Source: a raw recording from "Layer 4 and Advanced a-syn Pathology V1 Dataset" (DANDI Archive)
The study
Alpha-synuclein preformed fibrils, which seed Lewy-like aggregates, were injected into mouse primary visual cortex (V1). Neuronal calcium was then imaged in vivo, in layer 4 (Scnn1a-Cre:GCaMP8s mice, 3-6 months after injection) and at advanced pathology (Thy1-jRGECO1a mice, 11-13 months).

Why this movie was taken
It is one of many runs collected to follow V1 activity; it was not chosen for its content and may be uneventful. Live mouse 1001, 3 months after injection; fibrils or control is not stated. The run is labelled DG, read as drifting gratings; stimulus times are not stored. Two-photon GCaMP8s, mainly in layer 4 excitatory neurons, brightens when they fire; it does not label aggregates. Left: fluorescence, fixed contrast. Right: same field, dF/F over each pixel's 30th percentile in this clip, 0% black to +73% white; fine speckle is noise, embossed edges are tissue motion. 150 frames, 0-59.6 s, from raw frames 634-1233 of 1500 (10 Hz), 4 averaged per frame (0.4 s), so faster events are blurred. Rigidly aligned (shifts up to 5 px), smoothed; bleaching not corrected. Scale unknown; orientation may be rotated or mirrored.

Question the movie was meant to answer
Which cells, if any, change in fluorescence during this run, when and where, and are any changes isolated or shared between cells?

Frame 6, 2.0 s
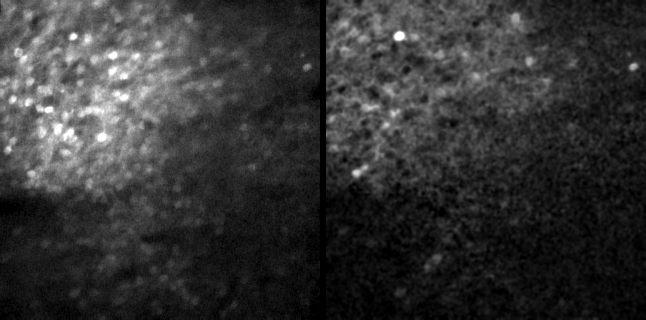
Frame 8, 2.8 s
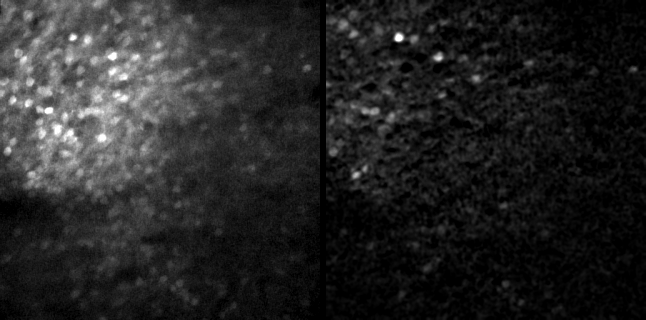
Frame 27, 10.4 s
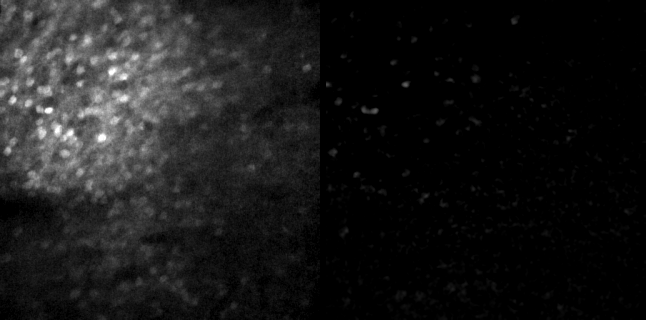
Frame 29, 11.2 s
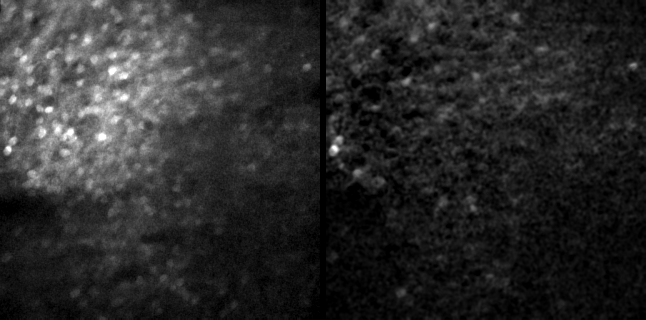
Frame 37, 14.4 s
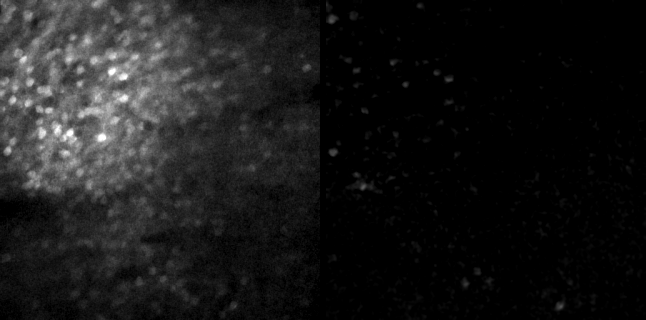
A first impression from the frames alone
The distant neuron fires at a nearly regular interval of about 4 s, twice that of the shared signal. Seen: this cell peaks near 1.2-1.6, 5.2, 8.8, 12.8-13.2, 16.8, 20.8, 24.8 and 29.2 s, successive gaps of about 3.6-4.4 s. It is quiet at about 32-40 s, then returns at 40.8 and 48.4-48.8 s, close to multiples of the same interval. Off-beat rises at 19.2, 27.6 and 46.4 s weaken the pattern. The notes treated these rises one at a time. Inference: the cell may follow a hidden trial cycle, for example a grating or blank onset, while the diffuse signal rises about twice per cycle at onset and offset. It could also be a bursting cell or a cell following cortical state. A cell tuned to one direction would not be expected to answer every trial, so broad tuning or an offset response is more likely if a stimulus drives it.

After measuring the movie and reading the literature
Edge neuron follows a 4-second, probably stimulus, cycle
A lone bright neuron in mouse visual cortex brightened in 11 of 15 four-second cycles, and a 4-second rhythm shared by many other cells in all four visual-stimulation movies, but neither of two no-stimulus movies, suggests it was following the unrecorded stimulus schedule.

The stimulus log that would decide this question is not stored, so the cause below is inferred.

An isolated neuron at the right edge of a visual cortex field rises repeatedly. The rises are real: ring-corrected peaks match the first reader's list, the ring has no 4 s rhythm, residual motion is uncorrelated, and removing the field-wide signal strengthens the rhythm. The cell rises at the start of 11 of 15 four-second cycles (8 of 8, then 3 of 7) and in mid-cycle in 1 of 15, by windows chosen after seeing the phase. The two halves of the clip agree in phase, 0.58 and 0.48 s (p=0.027).

Several measurements weaken the description. Early on the strongest component is about 2 s, not 4 s, with large and small rises alternating. A large off-beat event occurs at 46.4 s. Surrogates give only p=0.07 and 0.03, and free-period folding ranks 4.0 s eighth. All detected peaks pooled show no 4 s locking.

The population gives the stronger case. Spot-average spectra peak at exactly 0.250 Hz in 4 of 4 DG movies from three mice and 0 of 2 spontaneous movies. After removing duplicates, 30 of 223 to 90 of 212 spots are locked in DG runs, against 4 and 1 of 224. In this mouse's two DG runs both phase groups agree from the start of recording: 3.31 and 3.45 s, 0.76 and 0.72 s. An external schedule predicts this; a free-running rhythm does not. Mouse 1461, however, is mostly early, and one spontaneous run (1085) has a broad bump near 0.266 Hz with strong tile-level modulation. The spontaneous controls are another age or another mouse.

Averaging and excerpting were the same in runs without the line. Uniform light leak is disfavoured, since modulation is larger in bright than dark tiles.

Inference: trials last 4.0 s, perhaps 2 s grating and 2 s blank. In mouse 1001 most locked cells ramp up late in the cycle; a minority, including the target, give a brief early transient. They may mark opposite transitions, with the target perhaps an offset cell, but which half held the grating is untested. Its answer in 11 of 15 cycles argues against sharp direction tuning.

The cell is not exceptional: 36 of 250 picked spots lock more strongly. The nearest paper opened, PMC7092962, reports that nearly all mouse layer 4 cells respond to gratings. What is left as new is only the recovered trial period. Nothing links it to fibrils. The reader's hidden cycle is supported; its cause and the offset reading remain untested.

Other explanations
Cortical state or arousal rhythm (about 7%): predicts the rhythm without stimulation and no fixed phase from run start. 1085's 0.266 Hz bump is partly in its favour; the exact 0.250 Hz in 4 of 4 DG movies and matching phases in the two 1001 runs are against. State may set amplitude and skipped cycles.

Chance or intrinsic bursting in this one cell (about 10%): its surrogate p values (0.03-0.07) leave room; agreement between halves and with the early group is against. It cannot explain the population line.

Artefact (about 2%): averaging and excerpting were the same for spontaneous runs, which lack the line. Four-frame averaging strongly attenuates the 2.25 and 2.75 Hz signals that would fold to 0.25 Hz; faster aliasing before 10 Hz sampling cannot be excluded from these files but should not give cell-specific phases. Uniform monitor-light leak should be equal in dark and bright tiles, but modulation is about 3-6 times larger in bright tiles, and the target's ring lacks it.

Fibril pathology: untestable; injection status is not stored.

Sharp direction tuning: not favoured, as 11 of 15 cycles are answered and no 8-cycle repeat is visible in the cell. Population patterns repeat only weakly at lag 8 (0.03-0.23 in mice 1001 and 1155; -0.03 to 0.04 in 1461).

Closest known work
Nearest opened: PMC7092962 (passages): nearly all mouse layer 4 cells respond to drifting gratings. Same: grating-driven layer 4. Differs: 6.5 s grating, 13 s blank, slow imaging; offset timing not seen in the passages.

PMC6971207 (passages): Scnn1a-Cre layer 4 GCaMP6f, gratings 3 s on/5 s grey. Same cell class; differs in plasticity question and schedule.

PMC5519560 (passages): grating-driven neuropil in mouse V1, more reliable than cells. Resembles the shared field signal; layer 2/3, and no offset-cell result in the passages.

PMC8643497 (passages): fibril-seeded mice, somatosensory layer 2/3, more activity and synchrony; no visual stimulus in passages.

PMC9072422 (not opened; abstract): ON and OFF domains in mouse V1; luminance stimuli and receptive fields.

Left as new: only this dataset's inferred 4.0 s cycle. I did not open a paper showing grating-offset cells in layer 4.

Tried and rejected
Free-period folding of the target did not single out 4 s (best 3.6, 1.6, 2.4, 2.0 s). All detected peaks show no 4 s locking (p=0.63), only weak 2 s locking (p=0.035). Pattern correlation across cycles was too weak to recover direction order or to tell which half holds the grating. Spot counts first used 250 picks that included near-duplicates; removing them left the contrast intact. The reader's 10 Hz, 1500-frame test was impossible: only 600 raw frames, averaged in fours, are supplied.

